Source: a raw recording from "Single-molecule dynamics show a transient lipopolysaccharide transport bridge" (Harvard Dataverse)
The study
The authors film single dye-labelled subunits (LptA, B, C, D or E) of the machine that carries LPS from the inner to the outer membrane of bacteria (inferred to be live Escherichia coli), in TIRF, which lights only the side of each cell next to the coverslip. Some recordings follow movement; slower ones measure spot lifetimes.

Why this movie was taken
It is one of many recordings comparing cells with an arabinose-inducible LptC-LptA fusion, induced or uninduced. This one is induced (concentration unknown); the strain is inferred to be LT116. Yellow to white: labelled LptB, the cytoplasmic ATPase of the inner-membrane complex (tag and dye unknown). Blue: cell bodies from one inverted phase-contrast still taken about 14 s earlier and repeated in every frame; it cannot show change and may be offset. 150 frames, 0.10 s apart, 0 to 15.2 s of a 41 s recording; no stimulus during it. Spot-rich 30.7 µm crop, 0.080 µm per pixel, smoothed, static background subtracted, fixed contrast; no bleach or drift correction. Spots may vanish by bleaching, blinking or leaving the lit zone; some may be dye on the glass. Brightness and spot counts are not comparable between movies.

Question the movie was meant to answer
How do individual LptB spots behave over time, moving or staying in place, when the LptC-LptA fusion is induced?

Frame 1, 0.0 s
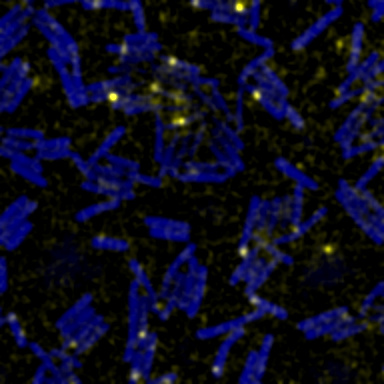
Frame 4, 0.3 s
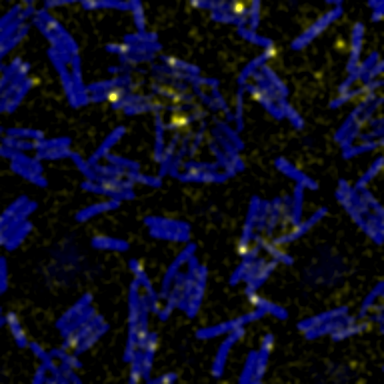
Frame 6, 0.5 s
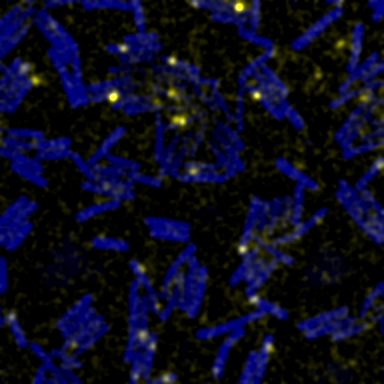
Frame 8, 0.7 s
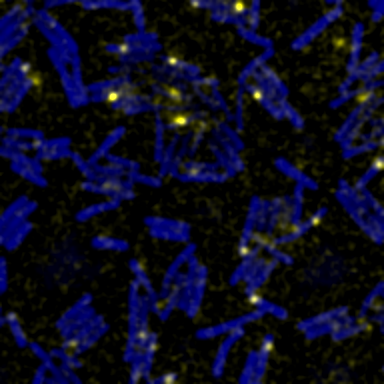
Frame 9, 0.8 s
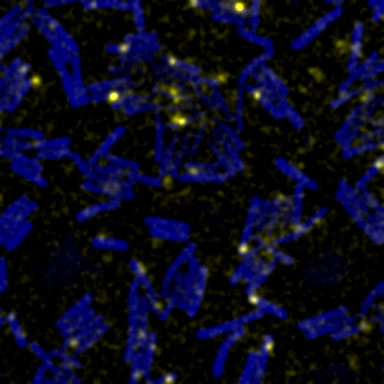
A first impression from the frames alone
LptB returns to the same few sites after dark gaps of up to about ten seconds. The notes find single returns; together they look like a general feature. The lower group's left cell end flashes at 2.9 s and again at 14.3 s at nearly the same point. The slender cell's tip region is lit in the first two seconds and again from about 11.2 s. The bent cell junction is bright at 2.6 to 3.1 s and weakly lit nearby at 14.3 s. The left interior site in the cluster is lit at 0.0 s and again at 15.2 s at nearly the same point. Inference: either a fixed complex carries a dye with very long dark states, or a stationary outer-membrane translocon serves as a docking site reused by different LptB-carrying complexes. The second would mean that bridge positions outlive individual inner-membrane partners, which would be informative about how the bridge is rebuilt.

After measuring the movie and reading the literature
Glowing spots sometimes return near the same place
Of four places said to light up again after a long dark gap, only one is a close match, and across six movies just 16 of 156 spots that went dark came back within a third of a micrometre after five seconds or more, which a blinking dye could explain as well as a reused docking site.

First, what is missing. The docking idea needs fixed cells, a second dye and an LptD channel; none exists here, so its cause is untested. The off-cell control could be run but is underpowered: after merging neighbours, 11/332 lit windows on cells and 3/79 away from cells showed a return (p=0.74), and 1/39 and 0/28 off cells at higher thresholds.

LptB is the ATPase that powers LPS export. The claim is that it reappears at the same few places after dark gaps of up to ten seconds. Of four named sites, one is a close return: the lower left end, 0.3 px between peak frames 29 and 141, or 1.4 px between averaged epochs, after 81 dark frames. One is a near return: the slender cell, 90 dark frames, but shifted 0.24 µm. The bent junction's late signal is one dim frame about 0.5 µm away. The left interior is dark only in frames 4-84 and then almost continuously occupied by wandering spots.

Is there a general tendency? With >=5 s of darkness and a 0.32 µm radius, 16 of 156 events that went dark returned over six movies, against about 2.4 expected from positions jittered locally. The excess reaches p<0.05 in three of six: main (3/27), other3 (1/30) and uninduced other5 (7/34). It does not in other2 (1/13), other4 (1/16) or uninduced other6 (3/36). At 0.16 µm it is 6/156, and 0/27 in main. So near-site return is real but rare and uneven, return to the very same point is mostly not seen in this movie, and fusion induction is not needed.

The favoured reading, about 85% for both forms together, is a dye in a long dark state on a slow carrier, or separate molecules landing in one small area. Similar brightness before and after at two sites fits the first; offsets, and signal beside the outline at the lower end, fit the second. The nearest opened paper, PMC11301680, shows TMR in live E. coli with long off-states and brief returns, and PMC7536177 shows long-tailed off-times. The dye here is unknown, so this is precedent, not proof.

Processing matters: zero clipping can make dim spots look dark, and a spot-rich 15 s excerpt favours finding pairs. The jitter null also ignores preferred positions such as cell ends. The source paper could not be opened. A reused translocon is not supported and not excluded, about 5%.

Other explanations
A. Same dye, long dark state, slow or stationary carrier: about 45%. For: returns above the null; similar brightness at two sites; precedent in print. Against: the 0.24 µm shift at the slender cell requires movement in the dark; the lower end is dimmer in its later epoch by median (77, then 49), though peaks match (115, 116).
B. Different molecules, or dye from the medium, landing in the same small area or re-entering the lit zone: about 40%. For: offsets at sites 2 and 3, moving spots at site 4, signal beside the outline at site 1, a near one-frame off-cell flash at (302,111). Against: a local-jitter null of 7-14 px is exceeded; that null does not model preferred positions such as cell ends.
C. Stationary translocon reused by different LptB complexes: about 5%. For: the 0.3 px peak match at site 1. Against: no sign of a second molecule; commonest in an uninduced movie, which neither requires nor rules it out. Not excluded.
D. Selection or threshold artefact as the whole story: about 10%. It accounts for site 3 and the framing of site 4, not the 80-90 frame dark runs at sites 1 and 2.

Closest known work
Nearest opened: PMC11301680. Same: live E. coli, single dye-labelled molecules that go dark for long periods and return briefly (TMR; not JFX650). Differs: MutS, reported per cell and not per site; our dye is unknown. Left as new: only that LptB recordings contain occasional near-site returns, which is not a new kind of result.
PMC7536177 (opened): repeated localisations of one immobilised fluorophore; for PS-CFP2 8% of off-times were 200 to about 9000 frames. Differs: lipid bilayer, other fluorophores and illumination.
PMC8727689 (abstract only): Lpt complex stability; the opening shown does not mention site re-use.
PMC10842706 (source; tried, could not be opened): the record's title says the bridge is transient; its treatment of site re-use is unknown.
Searches on repeated docking at one envelope site gave no match in titles and openings.

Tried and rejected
Recurrence without a darkness requirement gave about 50% returns in several movies: dominated by persistent spots crossing the threshold. A low darkness threshold left few eligible events, probably because it counts dim in-cell signal. Unmasked nulls for the grey movies (other6 p=0.026) were too easy; with a mask other6 is p=0.112. Unmerged window counts (14/332 and 4/79) counted some returns twice; merged they are 11/332 and 3/79. The earlier reading that off-cell returns are equally common is withdrawn: numbers are too small. The event test misses the lower-end site, because weak activity precedes its late flash. Mean signal during the dark gaps was at the 58th-91st in-cell percentile, so a faint remnant is neither shown nor excluded.
Processing: clipping at zero, smoothing and a fixed background can hide dim emission, making a dim spot look dark. The 30.7 µm crop was chosen as spot-rich, and 15.2 of 41 s are shown, which favours finding pairs and truncates gaps. The single phase still cannot show cell movement. No projection was used for the traces.

